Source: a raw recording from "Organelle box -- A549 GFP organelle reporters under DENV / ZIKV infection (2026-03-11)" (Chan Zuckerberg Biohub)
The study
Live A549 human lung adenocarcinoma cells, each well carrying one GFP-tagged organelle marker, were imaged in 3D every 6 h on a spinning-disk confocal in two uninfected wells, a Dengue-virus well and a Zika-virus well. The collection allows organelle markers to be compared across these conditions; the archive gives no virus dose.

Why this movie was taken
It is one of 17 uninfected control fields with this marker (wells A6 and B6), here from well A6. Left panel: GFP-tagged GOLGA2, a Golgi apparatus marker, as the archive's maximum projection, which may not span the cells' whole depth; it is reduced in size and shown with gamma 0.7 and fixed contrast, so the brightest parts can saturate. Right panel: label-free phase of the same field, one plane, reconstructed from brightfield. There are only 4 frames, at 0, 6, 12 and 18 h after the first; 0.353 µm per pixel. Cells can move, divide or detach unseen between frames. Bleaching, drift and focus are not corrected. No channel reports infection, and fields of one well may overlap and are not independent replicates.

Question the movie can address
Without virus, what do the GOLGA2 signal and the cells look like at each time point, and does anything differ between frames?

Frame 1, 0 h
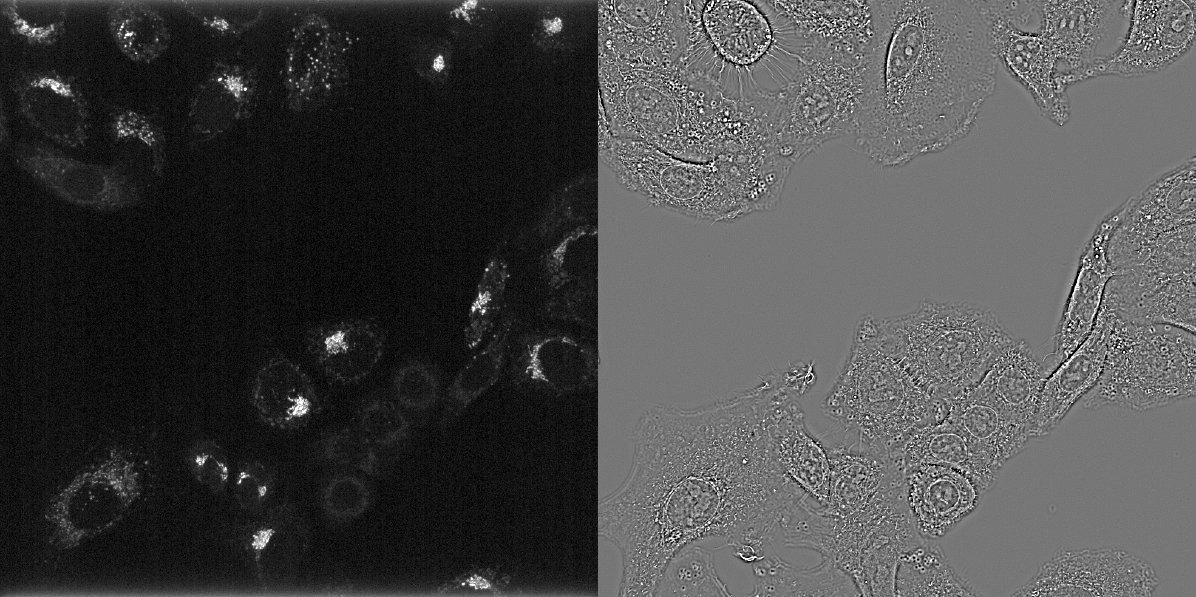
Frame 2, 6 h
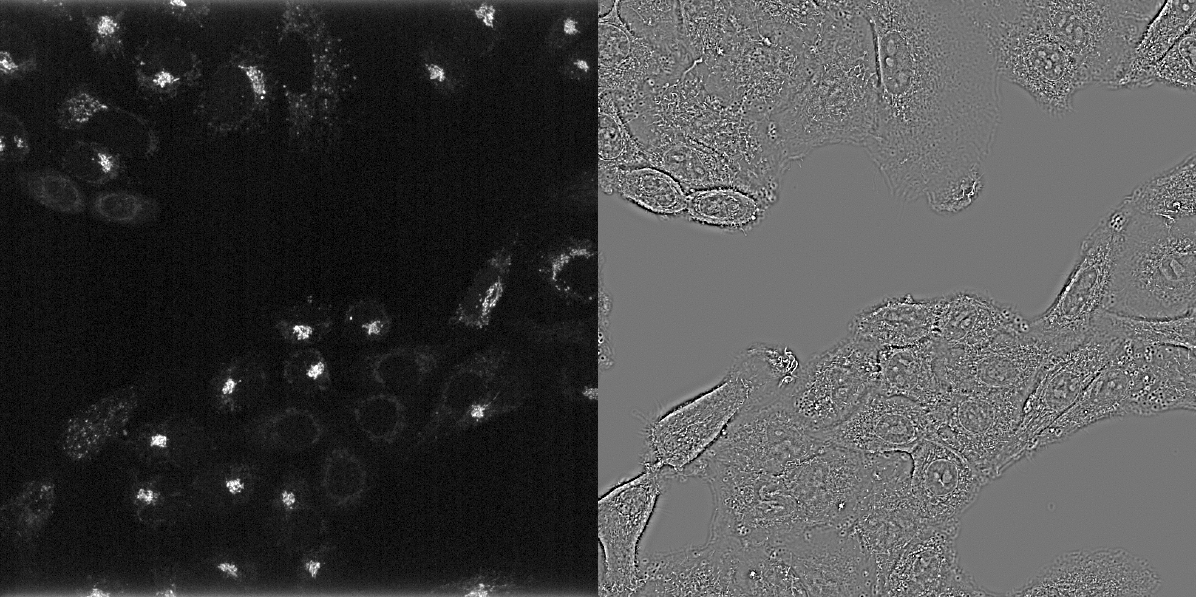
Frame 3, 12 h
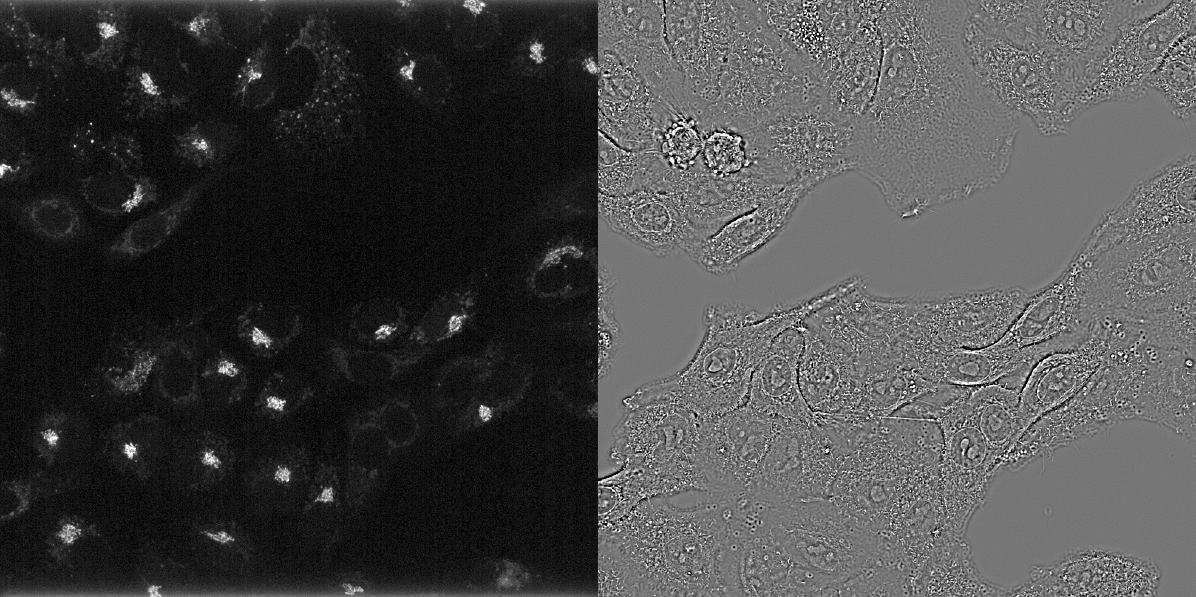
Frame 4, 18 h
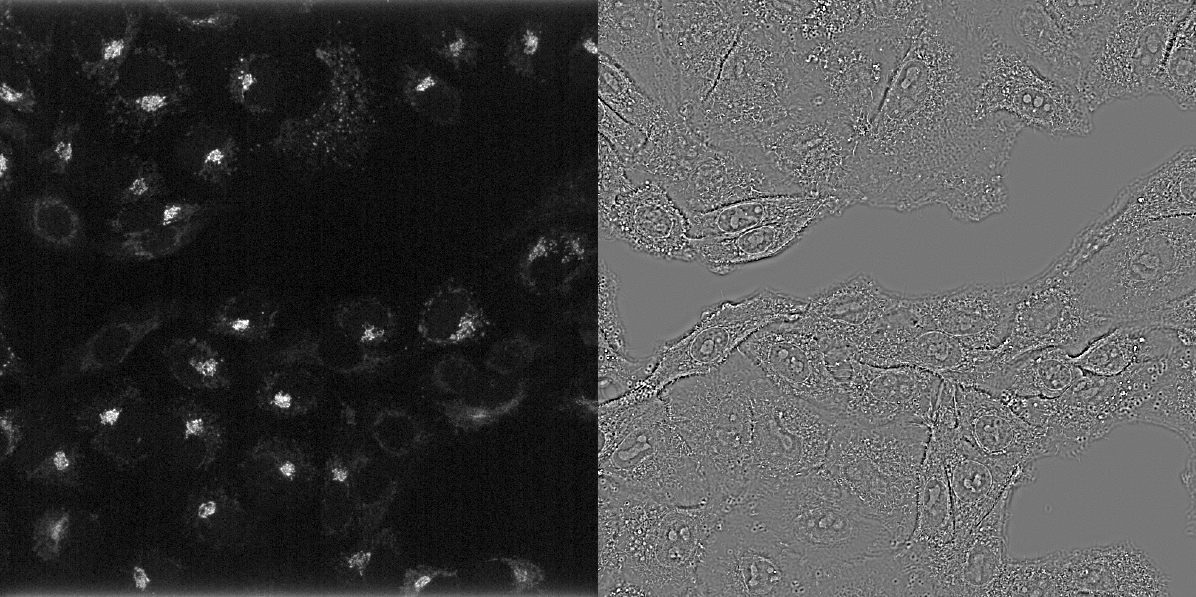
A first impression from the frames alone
Golgi stays dispersed for 18 h in one cell and shifts to its lamellar side. Seen: scattered GOLGA2 puncta in all four frames, an interphase-looking nucleus and no apparent division. The puncta lie over and around the nucleus at 0 h, then form a broad field between nucleus and free lamella from 6 h on. Established: mitotic dispersal lasts far less than 18 h, and microtubule gathering normally makes one ribbon. Inference: this is a stable mini-stack state that still responds to cell polarity, so the dispersed elements may follow the microtubule or centrosome layout without being linked. Senescence, polyploidy or acentrosomal microtubules could cause it. Without virus it mimics an infection-like dispersal.

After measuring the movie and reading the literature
One cell's Golgi found scattered at every look
In one uninfected lung cancer cell the Golgi, normally one compact body, appeared as dozens of separate dots in all four images taken over 18 hours; the dots stopped lying over and left of the nucleus after the first image, but never favoured the open side clearly more than the space available there.

The missing tests come first. No second Golgi marker, microtubule or centrosome label, DNA measure, full-depth stack or finer time sampling exists here. Whether these are mini-stacks, whether they are unlinked, and why, is untested.

What is seen is one cell, in 4 of 4 frames. Most cells in the field have a single bright Golgi clump (20, 24, 26 and 31 compact objects per frame). One large flat cell at the upper island's edge instead shows 69, 79, 85 and 107 detected dots, with none in empty gap. Its largest object holds 5-16% of the punctate signal, against 90-98% in fourteen compact-Golgi measurements, and the gap holds at every threshold tried. Its punctate signal, 74k-109k units, is like theirs (76k-146k) and well above five dim ring-like measurements (4.8k-8.4k). Blurring a compact Golgi yields 1-3 objects, so defocus does not explain it; projection could hide dim bridges between dots, however. The nucleus has nucleoli in every frame and keeps one contact line. That it is one cell, and that it did not reassemble between looks, are inferences.

The claimed shift is only partly right. Dots over the nucleus go from 16 to 0, 1 and 3, and the right-hand share of cytoplasmic dots rises 0.60, 0.73, 0.71, 0.90. The share of available area on that side is 0.79, 0.81, 0.80, 0.87. The dots thus start with a left excess and end about proportionate to space. That change goes against a purely geometric reading, because area barely changed over the first 12 h. With the narrow left strip excluded, dots never exceed area, and phase granules show a similar layout. Flattening of the cell would explain this; an active polarity response remains possible (about 25%). Masks are hand-drawn and the shift rests on one cell.

Repeats are few: by eye, none of three other uninfected movies has the same sparse-dot state, one has a looser fragmented ring, and one of two infected-well movies has two dotted cells in three frames. No frequency is claimed. A single uninfected cell suffices to show only that a scattered Golgi alone need not mean infection.

Nothing in the record reports this. The nearest opened paper, PMC13225716, scores A549 as mostly organized with a disorganized class. RPE1 Golgi spreading in S/G2 (PMC7290758) and dispersed GM130 in senescent fibroblasts (PMC4661525) are also known. What remains is persistence in one unperturbed cell at four looks: a small new case of a known kind.

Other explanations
1) Active response to polarity, centrosome or microtubules: about 25%, can coexist with the best reading. For: 0.60 to 0.90 rise and loss of left enrichment. Against: no clear excess over area; phase granules move similarly (granule centroid from +12.5 to +25.4 px, puncta +16.5 to +28.6 px); one cell, no marker.
2) Autofluorescent lysosomes: about 7%. For: phase at puncta above shifted positions at 0 h (129.0 vs 118.1±2.7), 6 h (123.7 vs 117.7±1.8) and marginally 12 h (121.1 vs 118.0±1.8). Against: absent at 18 h (118.9 vs 118.2±1.4); flux about 9-23 times that of dim ring cells. There is no untagged control.
3) Non-ribbon reporter pool, ER exit sites, or effect of the tag: about 10%, untested.
4) G2 spread Golgi: about 8%; four looks over 18 h and distant dots make it unlikely, but cell-cycle phase is unknown.
5) Reassembly between looks, or different cells at this site: about 10% each; sampling cannot exclude them.
6) Mitosis at each look: <2%; interphase nucleus in all frames.
7) Senescence or polyploidy: cannot tell. Nuclear ellipse 175, 213, 182, 220 µm², hand-drawn and not compared with neighbours.
Projection or focus artefact: under 3% for the scattering. Blurring a compact Golgi made 1-3 objects, not 50. Probabilities overlap.

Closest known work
Nearest: PMC13225716 (passages opened). A549 Golgi 'predominantly organized', with a plotted percentage of cells classed disorganized. Same line and same kind of minority class; differs in using population snapshots and ManII/GalTase markers. Left as new: one unperturbed cell found dispersed at four looks over 18 h.
PMC7290758 (passages opened): RPE1 Golgi compact in G1, around the nucleus in S/G2. Same: normal interphase spreading, includes live imaging. Differs: ribbons along the nuclear envelope, tied to cycle.
PMC4661525 (passages opened): GM130 dispersed in senescent TIG-1 fibroblasts. Same marker; senescence not tested here.
PMC6713163 (passages opened): review of ribbon unlinking in division, migration, differentiation.
PMC4178721 (passages opened): rhinovirus disperses GM130 in HeLa; compact/extended/dispersed scoring of fixed cells.
PMC6464164, PMC3846482, PMC8834581: search openings only.

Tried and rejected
Whole-field cross-correlation for drift gave large inconsistent shifts because cells move, so positions were taken relative to the nucleus. Automatic watershed compactness split the target and flagged dim cells as dispersed, so no population frequency of dispersal is given. The side fractions in a check used a mirrored nuclear tilt and were replaced. In uninfected2_0 the fixed threshold merged the dense ring into one object (0.82-0.91), so that cell fails the fragmentation measure used here. In DENV_6 one dotted cell measured 0.35, 0.24, 0.10 in the largest object, with only 11k-33k flux, so it is dimmer and less certain. Four hand-picked 'compact' positions missed their cells (0.1k-4k flux) and were not used. The lower-left dispersed cell of this movie could not be followed.

